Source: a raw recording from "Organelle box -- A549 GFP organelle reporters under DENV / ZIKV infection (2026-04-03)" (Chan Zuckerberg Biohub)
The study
Live A549 human lung adenocarcinoma cells, each well carrying one GFP-tagged organelle marker, were imaged in 3D every 6 h on a spinning-disk confocal, uninfected or infected with Dengue or Zika virus.

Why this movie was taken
It is one field of many in a systematic collection, not chosen for what it shows, and may be uneventful. It comes from well D5 (Zika virus). Other fields with this marker cover Zika (9 in all, well D5), Dengue (9, C5) and uninfected control (14, A5 and B5); fields of one well may overlap and are not independent replicates. Two grey panels show the same field. Left: GFP-tagged GOLGA2, a Golgi apparatus marker, as a maximum projection that may not span the whole cell depth, reduced in size, gamma 0.7, fixed contrast; the brightest parts can saturate. Right: label-free phase, one plane, reconstructed from brightfield. Scale 0.352 µm per pixel. Only 4 frames, at 0, 6, 12 and 18 h after the first; filming began a few hours after virus was added, dose not given. No channel reports which cells are infected. Bleaching, drift and focus are uncorrected, and cells can move, divide or detach unseen between frames.

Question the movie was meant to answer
Do the distribution and brightness of the Golgi marker, or the shape and number of cells, change over 18 h in a Zika-exposed well, and if so how?

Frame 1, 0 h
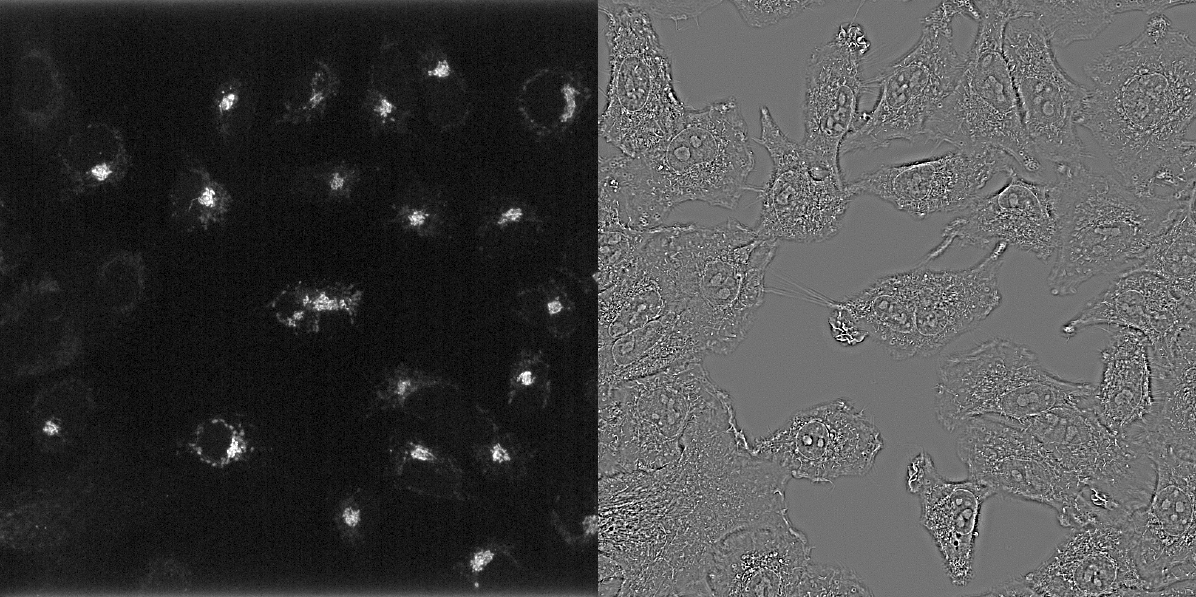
A549 cells keep their Golgi as a ribbon of linked stacks beside the nucleus, because dynein carries Golgi membranes along microtubules toward the centrosome. GOLGA2 (GM130) is a matrix protein on the cis face, where cargo arrives from the ER, and it helps tether vesicles and link stacks. From other work, Zika replicates on remodelled ER membranes, buds into the ER lumen and matures through the Golgi, where furin cleaves prM. The experiment therefore asks whether infection scatters, swells or dims this compartment, and whether cells round up or are lost.

At this point, a few hours after virus addition, most marker-positive cells have one compact, juxtanuclear Golgi, and the cells are spread, attached and have clear nuclei and nucleoli. Golgi shape already varies. One cell at the lower edge of the central gap has beads of GOLGA2 around its nucleus joined to a dense cap, and the central cell has a long, broken ribbon that runs along what look like two nuclei, so it may be binucleate or a close pair. Several large, flat cells show only faint, diffuse marker, probably low expression. With infection unmarked, and viral output probably still low this early, these variants are best treated as the baseline, not as viral damage.

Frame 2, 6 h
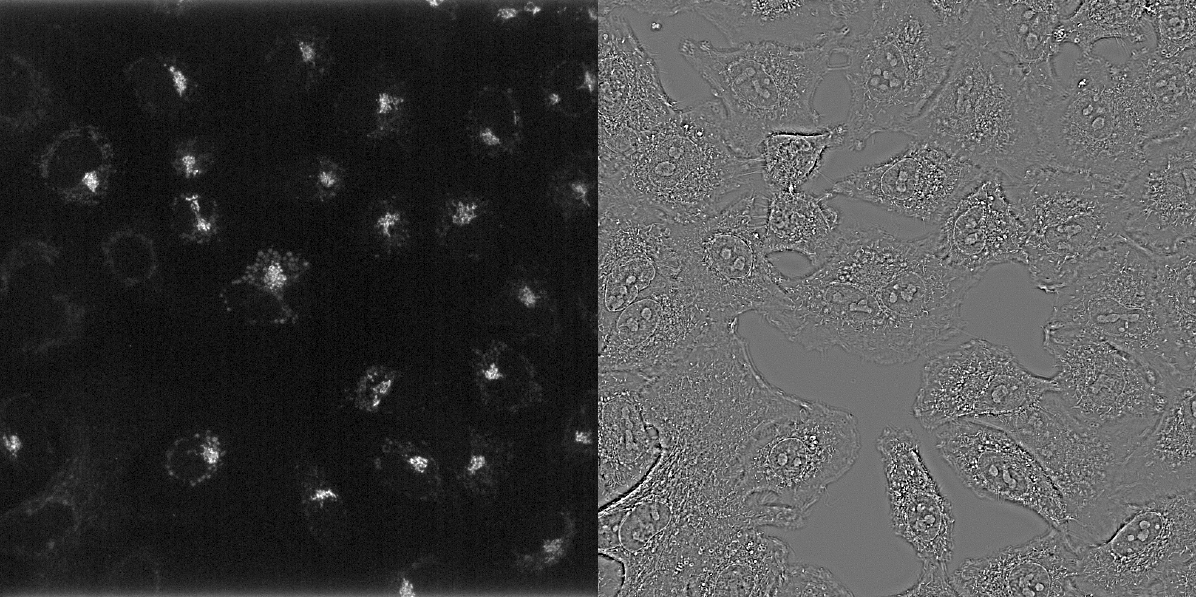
The GOLGA2-labelled Golgi stays mostly compact and juxtanuclear, while the cells flatten and migrate, narrowing the gaps, with no obvious death. The clearest remodelling is in the central cell. Its long ribbon has gathered into a granular cluster between two nuclei within one broad outline, with dimmer round spots around it. One shared Golgi favours the binucleate reading over a close pair. Dynein probably drew the stacks toward a common centrosomal region, though partial fragmentation into ministacks is also possible. Similar faint discs surround other Golgis, so some may be defocused puncta rather than swollen membranes.

The neighbour below it now carries its marker in several separate pieces, while the cell with the perinuclear beads keeps that pattern, as expected of a stable variant. Above the central cell, two small adjacent cells, each with its own Golgi, are probably daughters of an unseen division. Cell-to-cell changes like these do not yet indicate a Zika effect.

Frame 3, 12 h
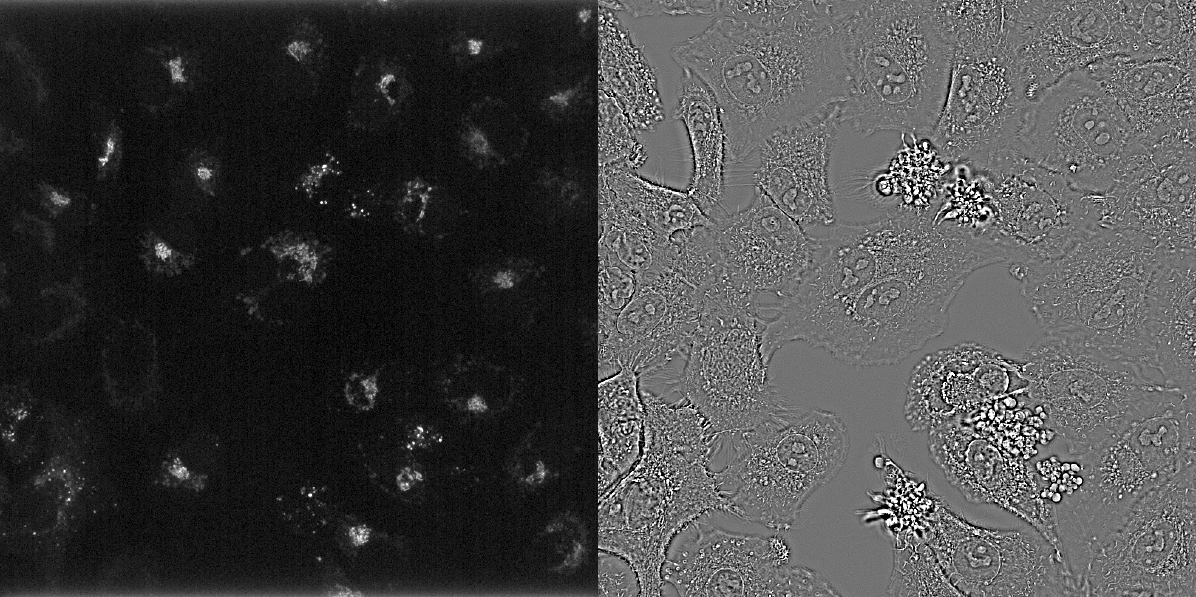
Several cells have died since 6 h, the first clear death in this field. Beside the central cell and below it, formerly spread cells have become clusters of rounded blebs and fragments, with thin retraction fibres at one upper cluster. This looks like apoptosis, in which actomyosin contraction drives blebbing. GOLGA2 there is scattered into bright, separate puncta. In other systems caspases cleave several golgins (PMC4635215), which probably helped dismantle the ribbon here, although the order of Golgi breakup and blebbing was missed. Three uninfected fields from two wells show almost no blebbing at this time, so imaging stress alone explains it poorly and Zika is a plausible trigger, not a proven one.

Most survivors keep a juxtanuclear Golgi, but some have opened it out. Two cells beside the lower clusters hold GOLGA2 as a ring. In one, the ring, about 11 µm across, surrounds a round, granular compartment beside the nucleus, and a cell beyond the clusters has a similar vesicle-rimmed body against an indented nucleus. In astrocytoma cells, Zika gathers ER into a toroidal viroplasm that indents the nucleus and lies close to the Golgi (PMC8699624), so these may be infected cells, but a vacuole or engulfed corpse is possible.

The binucleate central cell loosens its cluster into a network beside one nucleus, so the gathering at 6 h was not lasting. The perinuclear beads I called a stable variant have largely gone, leaving a compact Golgi. A large, flat cell at the lower left now has scattered puncta while still attached, possibly early stress.

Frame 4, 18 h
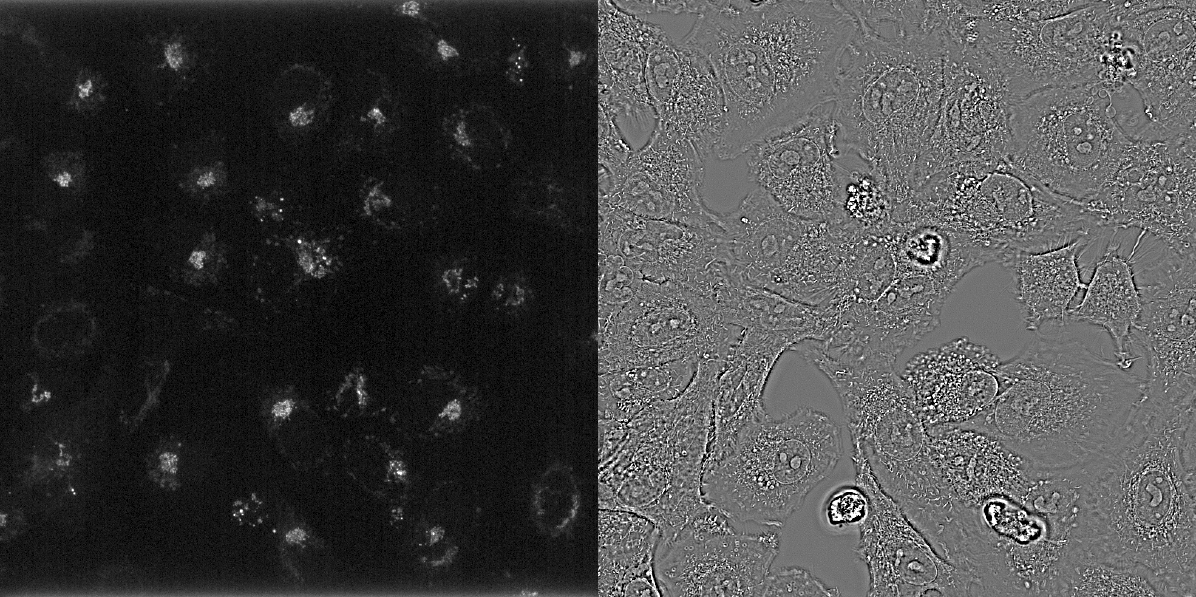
Death continues only sparingly, while most survivors keep a juxtanuclear Golgi. One new blebbed cell appears at the upper right, its GOLGA2 in separate puncta. Most earlier clusters of blebs have gone, and compact, rounded bodies now lie near those sites, probably condensed corpses; neighbours may be engulfing some, but one plane cannot show uptake. One body partly overlaps the binucleate cell's Golgi, so some bright puncta there may belong to the corpse, not to a fragmenting ribbon.

The lower-gap cell that ringed a juxtanuclear compartment stays attached but is now crowded with vesicles, and its GOLGA2 lies in two arms, so its altered Golgi has lasted at least 6 h without killing it. A cell below the upper cluster sites likewise has an arc of GOLGA2 among dense vesicles beside a sharply outlined nucleus.

Right of the central gap, one cell has apparently become two small neighbours joined by a thin bridge, each with a loose, piecemeal Golgi. Division is likely: elsewhere, CDK1 phosphorylation of GOLGA2 promotes mitotic Golgi disassembly (PMC6754406), and daughters rebuild it. Other cells migrate into the gaps. The flat lower-left cell remains attached with fewer puncta, weakening my early-stress reading.

Over 18 h the marker does not disperse through the population, but the typical surviving Golgi dims by about 40%. Uninfected fields dim by roughly 25-40% too, so bleaching or another shared cause probably accounts for most of this.

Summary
A549 cells hold their Golgi as a juxtanuclear ribbon, kept there by dynein-driven transport and linked partly through GOLGA2. At 0 h most marked cells had one compact Golgi, with a few beaded or elongated variants. By 6 h the cells had spread and moved into gaps, and a binucleate central cell had gathered its long ribbon into one granular cluster between its nuclei. By 12 h that cluster had loosened, and several cells had become blebbed clusters with scattered GOLGA2 puncta, consistent with apoptosis. Two survivors held GOLGA2 as a ring, one of them around a round juxtanuclear compartment. By 18 h one new blebbed cell had appeared, most earlier clusters had gone or condensed into rounded bodies, and neighbours had filled much of the space. Two small adjacent cells with piecemeal Golgis, joined by a thin bridge, were probably post-mitotic daughters. Most survivors kept a recognisable juxtanuclear Golgi, so full breakup accompanied death and probably division. From other work, Zika virions mature through the Golgi, but infection was not visible here.

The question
This movie answers it partly. GOLGA2 stays mainly juxtanuclear at all four times; scattering is clearest in dying cells at 12 h, and a few survivors open their Golgi into rings or arcs. The typical surviving Golgi loses about 40% of its marker signal by 18 h, but three uninfected fields lose roughly 25-40%, so dimming is not evidence of a Zika effect. Cell-free area shrinks from about 22% to 5% of the field as cells spread, and it shrinks in the uninfected fields as well. Death differs more: blebbed clusters and corpses are abundant by 12-18 h in this field and become common in two others from the same well, whereas the uninfected fields stay nearly free of them apart from one patch at 18 h. That favours a Zika-linked effect, but one infected well, unmarked infection and an unknown dose prevent attribution. Losses, probable divisions and migration leave no reliable net change in number.

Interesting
1. Deaths first appear between 6 and 12 h, some beside one another. They could reflect local viral spread, death signals passing between neighbours, or a shared stress. In one study, Zika left wild-type A549 cells largely intact and killed cells lacking the RNA sensor RIG-I (PMC7349056), so weak interferon defence or a high dose might matter here. The adjacency is clear, the cause unknown. Test with caspase and viral-antigen labels, faster imaging, and clustering statistics across replicate wells.

2. The binucleate cell reshaped its Golgi from a ribbon to a cluster and then a looser network, with one main mass and a weaker patch near the other nucleus. Its two nuclei may share several centrosomes that compete to gather Golgi membrane. Remodelling is fairly certain, the mechanism speculative, and a corpse partly obscures 18 h. Test with centrosome and microtubule markers.

3. At 12 h, two cells beside the lower blebbed clusters had ring-like GOLGA2. In one, the ring, about 11 µm across, matched a granular compartment beside the nucleus, and another cell had a similar body against an indented nucleus. Zika's toroidal viroplasm, which lies close to the Golgi and indents the nucleus in astrocytoma cells (PMC8699624), fits this look and timing; a vacuole, an engulfed corpse or projection are alternatives. The match in position is clear, its identity a guess. Test with double-stranded RNA or viral protein labels, an ER marker and 3D stacks.

